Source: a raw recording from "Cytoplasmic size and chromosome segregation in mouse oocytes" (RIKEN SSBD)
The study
The authors artificially halve or double the cytoplasm of mouse oocytes, film controls alongside, and examine the spindle, which forms without centrosomes, and the chromosomes during meiosis I.

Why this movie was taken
It is one of many raw recordings made to compare oocytes of different cytoplasmic size; the file name ties it to Figure 1C. Whether this oocyte is halved, doubled or control was not recorded, and the meaning of "L1" is unknown. It was not chosen for what it shows and may be uneventful. Left panel: confocal fluorescence, a maximum projection of 11 planes 4 µm apart; green (EGFP) is probably spindle microtubules and magenta (mCherry) probably chromosomes, both inferred. Right panel: transmitted light, middle plane only. Field 53 µm, 0.119 µm per pixel, so the whole cell may not be in view. 198 frames, about 5.03 min apart, 0 to 989.9 min; the stage at the first frame is not recorded. 26 frames are missing and black. Whole-field jumps are probably the microscope re-centring. Images are smoothed, with fixed contrast per channel, so a weak channel may show mostly background; bleaching is uncorrected.

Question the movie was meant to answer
How do the spindle and chromosomes behave over time in this oocyte, and, across the collection, does this depend on cytoplasmic size?

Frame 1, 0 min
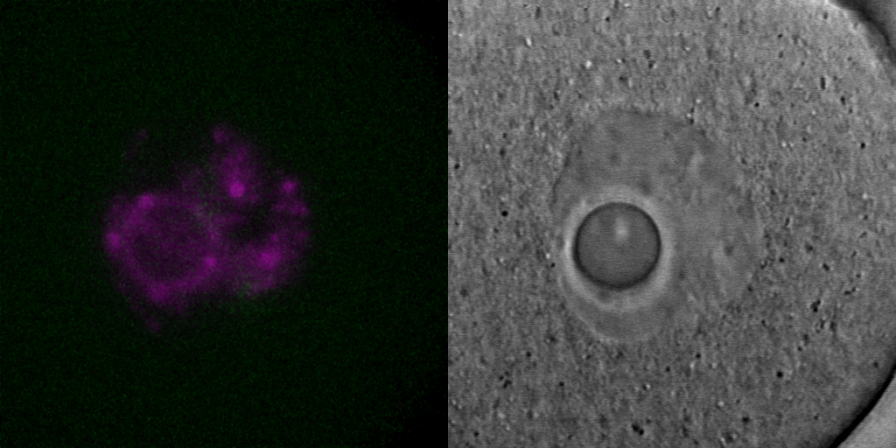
This mouse oocyte is still in prophase I arrest, with an intact germinal vesicle: transmitted light shows a smooth nucleus about 24 µm wide, cleared of cytoplasmic granules and holding one dense nucleolus of about 10 µm. The chromatin (probably the mCherry signal) wraps the nucleolus as a rim and extends in patches through the rest of the nucleus. The rim suggests the surrounded-nucleolus arrangement typical of fully grown, meiotically competent oocytes, and the brighter foci are probably heterochromatin clusters. The presumed microtubule marker shows no spindle or obvious organising centre, only a faint, diffuse signal, as expected while the envelope keeps cytoplasm and chromosomes apart.

In mouse oocytes generally, falling cAMP lets CDK1 activate, the envelope breaks down and the nucleolus disperses. Microtubules then grow around the chromosomes from acentriolar organising centres and through chromosome-driven assembly. The mass becomes bipolar over hours, bivalents align, and the spindle moves to the cortex, where homologues separate and a polar body forms.

Changing cytoplasmic volume could alter the supply of spindle components and the dilution of chromosome-derived signals, including the checkpoint that delays anaphase. This oocyte's size class is unknown, and its edge enters only at one side of the field, so its volume cannot be judged.

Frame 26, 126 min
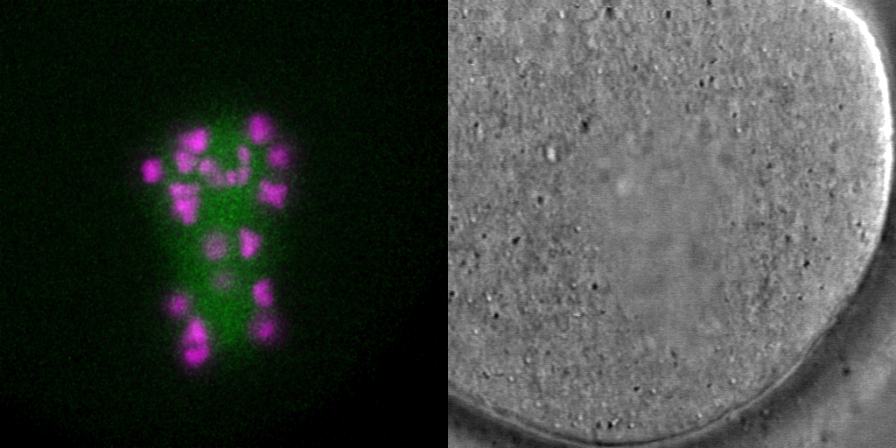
The oocyte has resumed meiosis and built an elongated spindle, with its chromosomes still in prometaphase. Nuclear envelope and nucleolus vanish from transmitted light between 30 and 35 min, so the oocyte was probably already leaving arrest at the first frame. Chromatin then condenses from threads into clumps by 60 min and separate bodies by 75 to 80 min, probably bivalents, as CDK1 activity rises.

The presumed microtubule marker appears beside the chromatin by 55 to 60 min and by 80 min forms a column nearly 30 µm long, which excludes granules. Chromosomes collect around both ends of this column, in groups whose centres lie about 17 µm apart, with one between. This is unlikely to be anaphase: it comes within an hour of breakdown, without prior alignment, and by 126 min more chromosomes lie between the groups, suggesting congression has begun. Probably microtubule sliding and motor forces on chromosome arms carried them outward while kinetochore attachments were immature. Mouse oocyte spindles usually start as an apolar sphere that elongates gradually through KIF11 sliding [PMC12457643], and in three other recordings of this collection the mass stays nearly round until roughly one to two and a half hours after breakdown. This elongation, within about 45 min, is therefore early; whether cytoplasmic size contributes is unknown.

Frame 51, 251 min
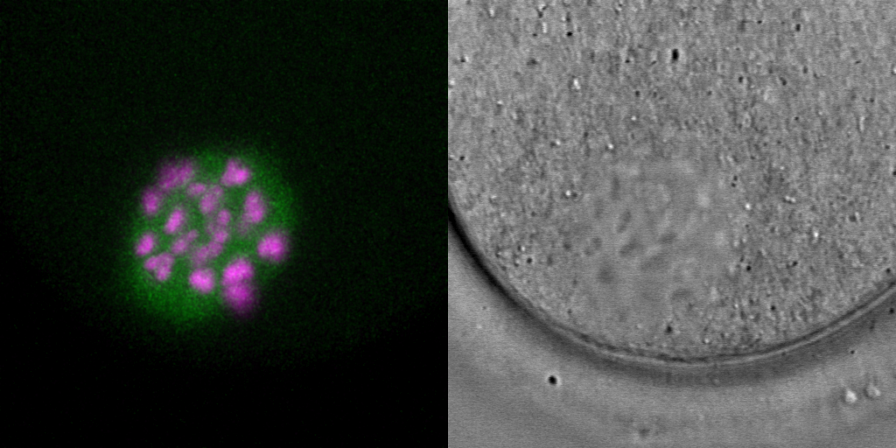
The bivalents have left the two end groups and spread through a broader spindle, so congression is progressing and homologues have not separated. This strengthens the case against anaphase. By 191 min many chromosomes are elongated roughly along the spindle's long axis, as expected if opposite poles are pulling on homologous kinetochores, although attachments are not visible here. Microtubules now extend past the chromosomes at one end, whereas earlier chromosomes sat around both ends.

Between 191 and 231 min the spindle's projected length falls from about 30 to 22 µm, while its width changes little. It may have shortened, or tilted toward the viewing axis. Tilting is plausible because many chromosomes now share the single transmitted-light plane, perhaps a loose plate seen nearly face-on. Alignment therefore cannot be judged.

The spindle's near edge now lies about 3 µm from the cortex, down from roughly 8 µm. This could be early actin-dependent migration, but the oocyte rolling would also change the apparent distance.

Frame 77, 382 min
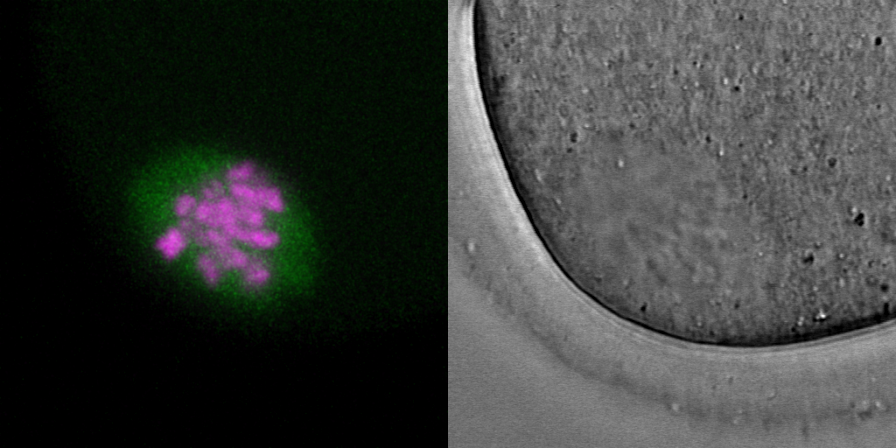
The bivalents have drawn into a tighter, still loose plate between two microtubule-filled spindle halves, so the oocyte is nearing metaphase I with no sign of homologue separation. By 296 min the presumed microtubule signal projects beyond the chromosomes on both sides. Its projected length then varies between about 21 and 25 µm, which supports the earlier suggestion that tilt explains some of the apparent shortening.

Most gathering comes after 317 min. Many bivalents now lie as parallel rods along the spindle axis, probably stretched by opposing kinetochore pulls as end-on attachments mature. One remains offset to the side, though within the broad midzone, and tilt could account for part of the compaction.

Nearly six hours after envelope breakdown, persistent cohesion and possibly checkpoint signalling would explain the wait, which is ordinary for mouse oocytes. The spindle lies roughly parallel to the cortex, about 5 µm away, so the earlier hint of migration is not sustained.

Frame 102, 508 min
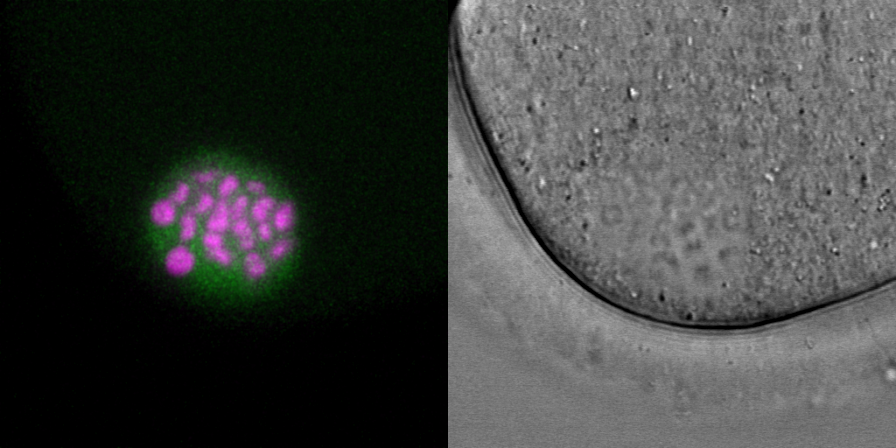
The spindle has turned steeply toward the viewing axis, revealing that the bivalents form a broad metaphase-like plate with no visible homologue separation. At 402 min the presumed microtubule signal is still about 24 µm long and extends past the chromosomes on both sides; from 457 to 508 min it is nearly round, about 19 to 20 by 17 to 18 µm. If its true length is unchanged, that is a tilt of perhaps 50 to 60°. Many chromosomes share the single transmitted-light plane, which favours rotation over collapse into a sphere. Whether the spindle or the whole oocyte turned is unclear.

Roughly 20 bodies can be counted at 508 min, matching the mouse's 20 bivalents, though overlap could hide some. They keep their spacing while shifting slightly, probably because each is held by its own kinetochore fibres. One or two bright, rounded bodies persist at the rim and may be bivalents seen down their length or lying off the plate; this view cannot tell.

About eight hours after breakdown, cohesion apparently still holds. Movement toward the cortex along the viewing axis would now be hidden.

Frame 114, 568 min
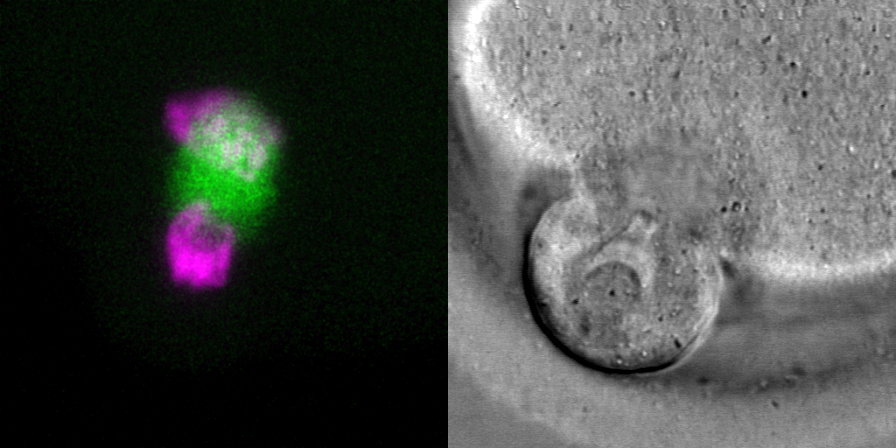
The oocyte has gone through anaphase I and is extruding its first polar body, so cohesion along the chromosome arms has released. At 523 min the spindle tips partly back, showing the bivalents as a band about 11 µm deep with presumed microtubules on both sides, still unseparated. They keep their metaphase spacing until 543 min; by 548 min they have become smaller, more numerous bodies, probably separated homologues in two sets overlapping along the viewing axis. Anaphase therefore starts about 8.5 hours after envelope breakdown, presumably when APC/C activation frees separase. The rounded bodies at the rim did not prevent it.

The cortex bulges into a granule-poor lobe only once the homologues have parted, at 548 min, as expected if protrusion starts after anaphase onset [PMC6168559]. By 568 min it is a rounded lobe, the forming polar body, about 22 µm wide. One chromosome mass lies inside it and the other in the oocyte, roughly 14 µm apart. The presumed microtubule marker brightens between them, near the neck, as expected for a bundled central spindle guiding actomyosin constriction, although the side-on view may add to the brightness.

The spindle was within a few micrometres of the cortex before anaphase, but actin-driven migration can also continue after anaphase onset [PMC6168559]. A small group sits beside the oocyte's main set; overlap prevents counting.

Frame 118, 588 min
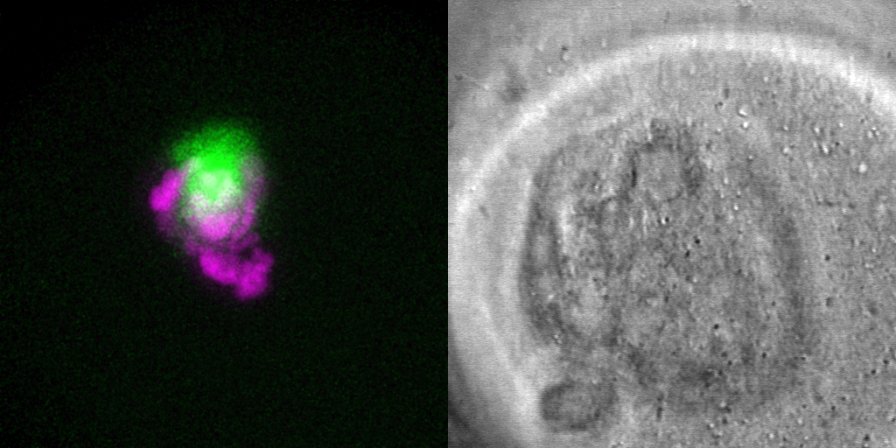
The oocyte is still in late anaphase or telophase of meiosis I, and the daughter cell's separation is unfinished. The lobe loses its narrow-necked profile by 578 min, when a cleft shows clearly on only one side, and at 588 min an oval outline about 33 µm across overlies the oocyte. The cells have probably rotated so that the polar body is seen nearly face-on, but widening or partial regression of the furrow could look similar.

The presumed microtubules condense into a brighter mass. It coincides with a granule-poor patch, which at 588 min has a dark rim about 7 µm wide, perhaps the microtubule-filled neck viewed along its axis.

The chromosomes appear as three groups at 578 min, then as an arc around the microtubules with a trailing chain and a side cluster. Tilted, overlapping sets could explain this; uneven segregation or lagging chromosomes cannot be excluded.

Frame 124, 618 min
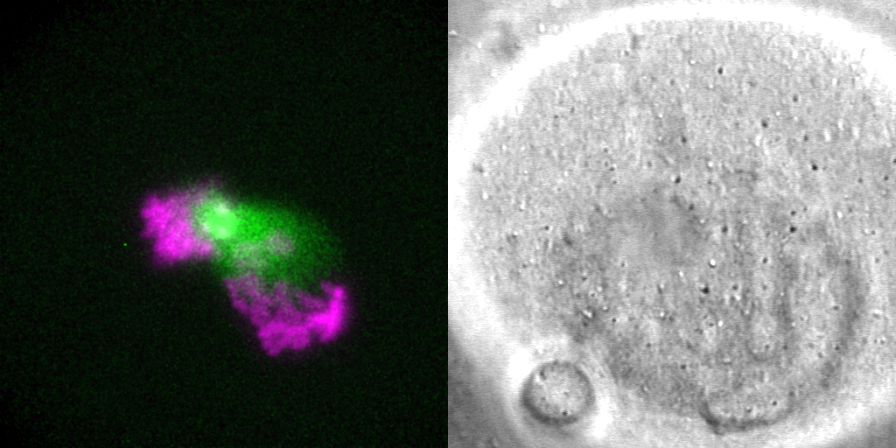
The oocyte is late in meiosis I exit: the segregated chromosomes now resolve into two masses about 17 µm apart, favouring overlap over a third, missegregated group. The trailing chain still seems to join them at 598 to 603 min, but by 608 min a gap opens and it merges with the broader mass. One faint body within the microtubule mass may be a lagging chromosome or just overlap.

The presumed microtubules divide into a persistent bright spot about 4 µm wide beside the compact mass, probably the bundled midbody, and a dimmer domain that expands along the broader mass. That domain may be central-spindle remnant tilting into view or early assembly of the meiosis II spindle, but chromosomes at only one edge mean no bipolar spindle is evident.

The overlapping oval outline shifts into a crescent, consistent with the polar body rolling; which mass it holds and whether abscission is complete remain unclear. A small cortical body rounds to about 8 µm without detectable chromatin, perhaps a cytoplasmic fragment.

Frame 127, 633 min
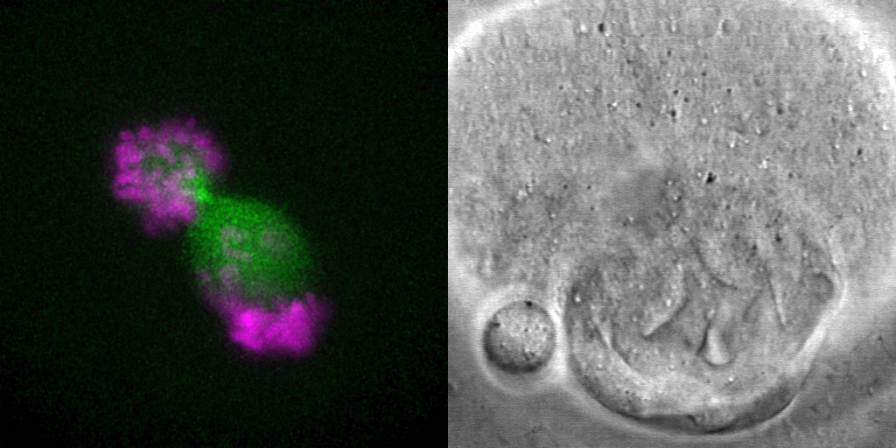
The oocyte seems to be finishing meiosis I cytokinesis while the chromosome set it retains opens up around new microtubules. The bright midbody-like focus turns into a narrow bridge, shrinking from about 4 to 2 µm, and the chromosome masses move from about 16 to 21 µm apart. This fits furrow closure, though rolling from an end-on to a side view would add to both changes.

On the oocyte's side, the compact mass opens by 628 to 633 min into a loose ring with faint microtubule signal inside, perhaps early spindle assembly without an intervening nucleus.

On the other side of the bridge, the presumed microtubules form a dome about 14 µm wide, tapering to the bridge and capped by a chromosome clump at its far edge. This is the shape expected of the polar body's half of the central spindle, and two other recordings of this collection show the same cone after division. At least three small chromosome bodies lie within it, so the single faint body noted earlier understated the number. They may be laggards, or dyads captured by new microtubules; overlap in depth remains possible.

The crescent becomes a folded lobe about 33 µm wide. Dome and clump overlie it, so it probably holds them, but complete abscission is not shown.

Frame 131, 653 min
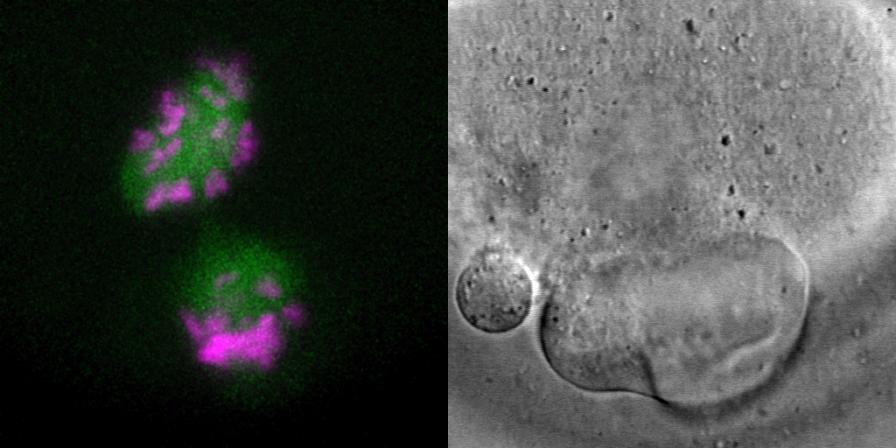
The oocyte is moving into meiosis II without an intervening nucleus: the chromosome set it retained is building a new spindle. That set lies over granule-poor oocyte cytoplasm. Its faintly filled ring opens by 648 min into separate rods, probably dyads, around a microtubule-filled centre. By 653 min the presumed microtubules form an ellipse about 21 by 12 µm, with chromosomes scattered along its surface and no plate. This suggests early prometaphase II, probably through renewed CDK1 activity and chromosome-driven assembly; tilt could exaggerate the elongation.

The bridge fades from a bright focus to a faint strand and is no longer distinct at 653 min. Midbody disassembly or abscission would explain this, though it may have tilted away.

The set over the lobe stays mostly clumped beside a dimming microtubule dome, with a few bodies inside and one separated at its side. The lobe, its internal folds mostly gone, remains about 31 µm wide. That is broad in projection but not clearly unusual: control first polar bodies measure about 41 to 43% of the oocyte's diameter [PMC7341875], roughly 30 µm for a full-sized mouse oocyte.

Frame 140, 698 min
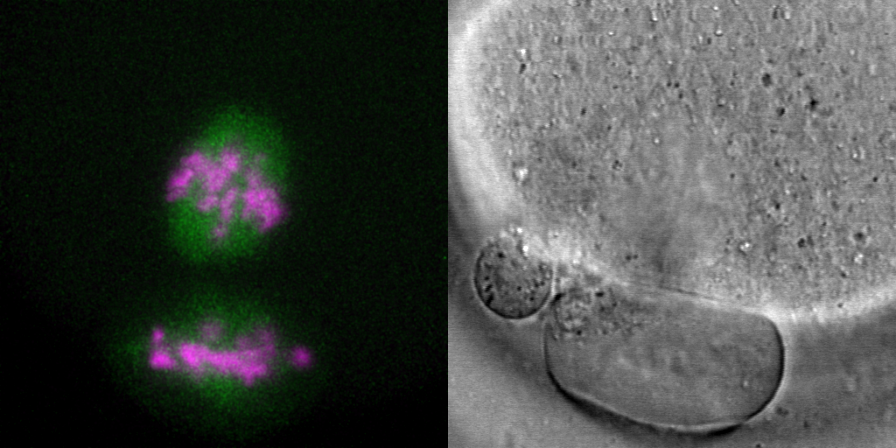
The oocyte has built a bipolar meiosis II spindle, and its chromosomes are congressing in prometaphase II. By 663 min the dyads leave the spindle surface for an uneven central band, with presumed microtubules projecting past them on both sides, probably as sister kinetochores attach to opposite poles. The spindle's axis swings to point at the polar body, about 3 µm from the cortex. Its projected length falls from roughly 26 to 19 µm while the band broadens along the axis, which suggests tilt as much as shortening, so alignment cannot be judged.

The lobe now shows a continuous boundary with the oocyte and clearly contains the other chromosome set, so it is a polar body about 28 µm wide, though a thin bridge could persist. Its clump flattens into a bar about 19 µm across, with one body still at the side. Faint microtubules flank both faces, favouring a second, weaker spindle-like array over the central-spindle remnant suggested earlier. Shared cytoplasm inherited before closure could supply it.

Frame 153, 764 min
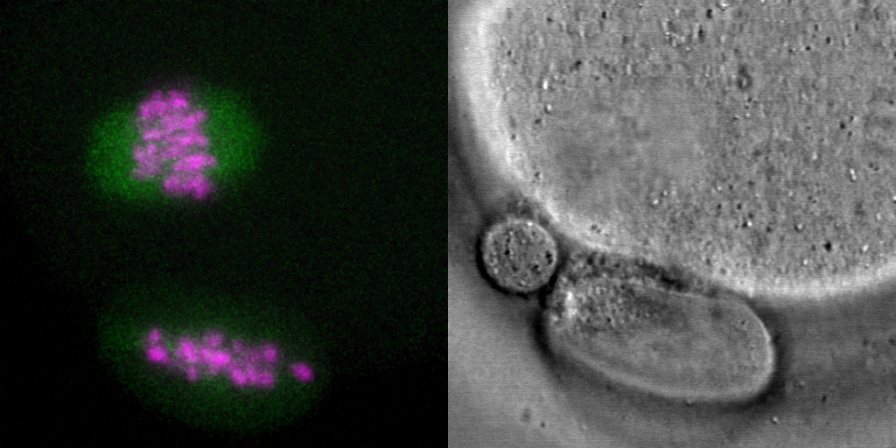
The oocyte has reached metaphase II, or close to it. Up to 724 min its dyads still look spread along the spindle over about 11 µm, but by 729 min they form a band about 8 µm deep, with presumed microtubules on both sides. Because the spindle axis also turns by about 20° in those five minutes, some of this gathering is probably a change of view, supporting the earlier suspicion of tilt. The axis swings away from the polar body and the spindle lies about 20 µm long, while the two chromosome sets move from roughly 20 to 26 µm apart. Spindle movement or oocyte rolling would explain this; one end stays within a few micrometres of the cortex.

The band loosens at 749 min, when the spindle also looks shorter, recovers at 754 min, and widens again to about 9 µm at 764 min, with rods along the axis. No gap opens, so tilt or stretch under kinetochore tension fits better than anaphase II. Mouse oocytes normally arrest here through Emi2 inhibition of APC/C.

In the polar body the chromosomes resolve into discrete bodies, but the microtubule signal becomes dim and diffuse, suggesting its spindle-like array is disassembling.

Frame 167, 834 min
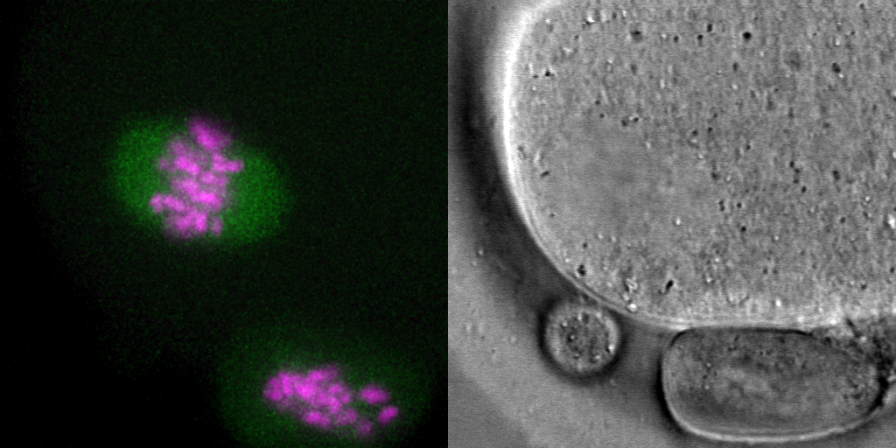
The oocyte is holding a bipolar meiosis II spindle, consistent with metaphase II arrest: about 100 minutes after the dyads gathered into a band, no gap has opened between sister chromatids. Presumed microtubules still flank the band on both sides. The spindle axis turns by about 30° over the interval, and its projected length rises slightly, from about 19 to 20 µm at half its peak signal, through real growth or less tilt. The band narrows by 789 min, loosens, tightens again at 824 min and is broad at 834 min. This reversibility weighs against anaphase; changing tilt and coarse depth sampling probably explain much of it, although individual dyads may also shift under kinetochore tension. One that juts poleward at 809 min no longer stands out at 824 min. Emi2 would keep APC/C inhibited, preserving cohesion until fertilisation, but neither is visible here.

The polar body's chromosomes change more. Their 20 µm bar shortens to about 15 µm and thickens into a clump, with two or three bodies beside it from 789 min. With only diffuse presumed microtubule signal, they are probably drifting without organised spindle support, though rotation could also rearrange them in projection. The small cytoplasmic fragment moves clear of the polar body, so the two appear unconnected.

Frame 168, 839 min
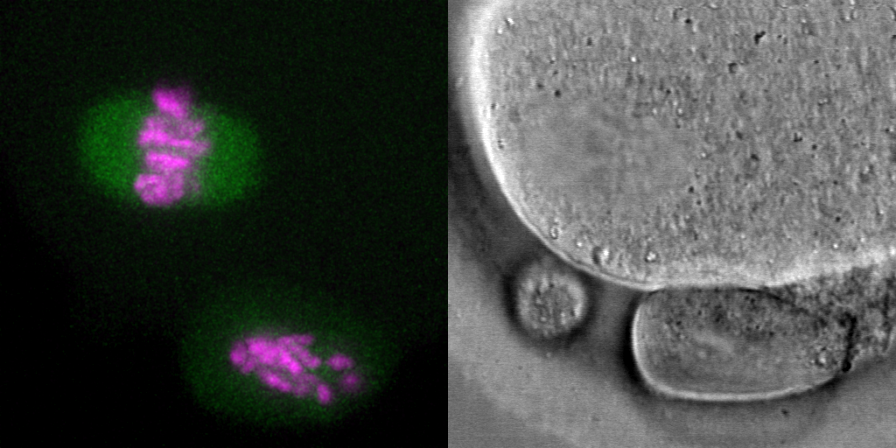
The oocyte remains in what looks like metaphase II, and the loosening noted at 834 min has reversed within five minutes. The chromosome band narrows from about 9 to 8 µm along the spindle. Several dyads now lie as parallel rods along the axis, as expected if sister kinetochores are pulled toward opposite poles with cohesion still holding. No gap opens between sisters, and presumed microtubules still flank both sides over an unchanged length of about 20 to 21 µm, so this was not the start of anaphase II.

The spindle axis turns by roughly 10°, while its nearer end stays about 5 µm from the cortex and the two chromosome sets stay about 30 µm apart. A small spindle rotation, with some change of tilt or focus, could account for a change this small, though dyads may also have moved back toward the equator. One chromosome group still sits at the plate's rim, partly beyond the detectable microtubules.

The polar body's chromosomes keep their clump and outlying bodies, still without a distinct spindle.

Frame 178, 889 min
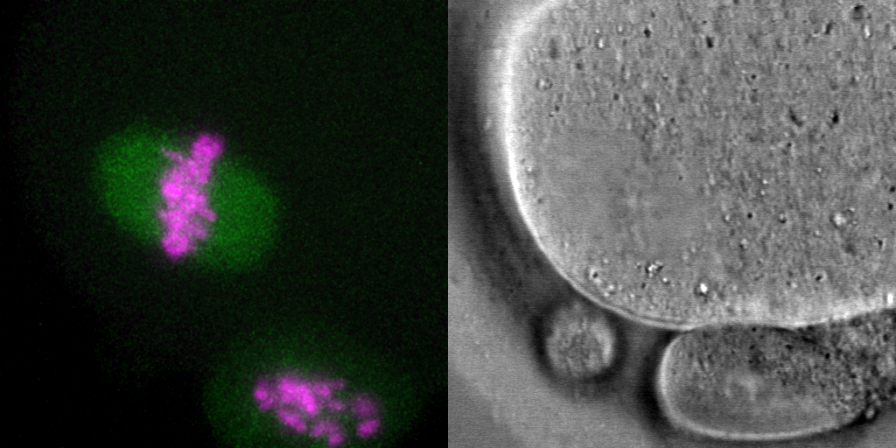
The oocyte is still holding metaphase II, with a plate that tightens only briefly. At 854 min the dyads draw in from about 8 µm deep along the spindle to about 6.5 µm, but at 859 min the band is 8 µm deep again, and it then varies between about 7 and 7.5 µm to 889 min. No sister gap opens, and presumed microtubules flank both sides over about 21 to 22 µm, so balanced kinetochore pulling with intact cohesion still fits.

The spindle axis swings by about 15 to 20°, while the plate turns only 5 to 10° and so lies more obliquely; the nearer pole stays about 4 to 5 µm from the cortex. The spindle probably pivots slightly, though tilt would also alter plate depth. At 879 min a thin chromosome projection extends about 4 µm from the plate's rim toward that pole, then fades and shortens. It may be a stretched dyad or trailing arm, but one such body is not anaphase. The rounded group at the rim persists.

In the polar body, the chromosomes loosen slightly into rounder, separate bodies, with no distinct spindle, as expected without organised microtubule support.

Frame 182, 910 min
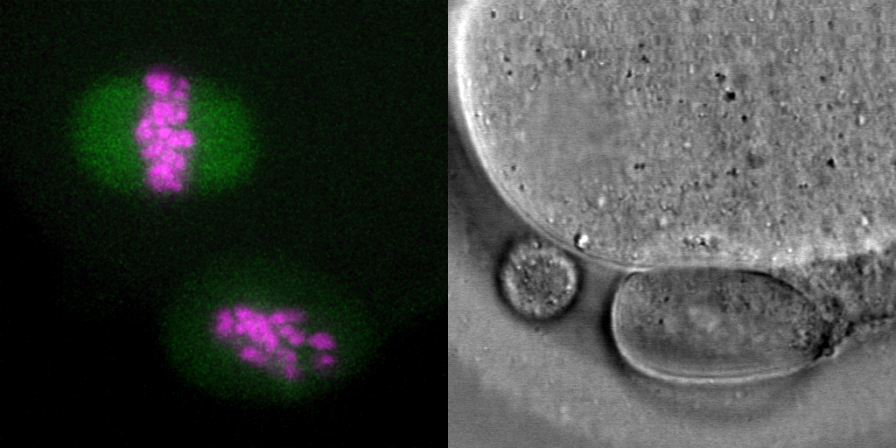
The oocyte is still arrested in what looks like metaphase II, nearly three hours after its dyads first gathered into a band, and its plate keeps fluctuating without sister separation. The band loosens at 899 min to about 9 µm deep, with one rod jutting roughly 3 µm further toward the pole nearer the cortex. By 904 min the rod no longer stands out, and at 910 min the dyads form a compact plate about 5 to 7 µm deep, between two microtubule-filled halves. Reversible excursions fit individual dyads shifting under unequal kinetochore pulls while cohesion holds, although tilt may exaggerate them.

The spindle axis swings back by about 20°, while its length stays near 23 µm and its nearer pole about 4 µm from the cortex. The polar body's chromosomes keep their arrangement, so the spindle probably pivots within the cytoplasm rather than the whole oocyte rolling. The rounded group at the plate's rim projects at 904 min but lies in line by 910 min, making a permanently unaligned chromosome less likely.

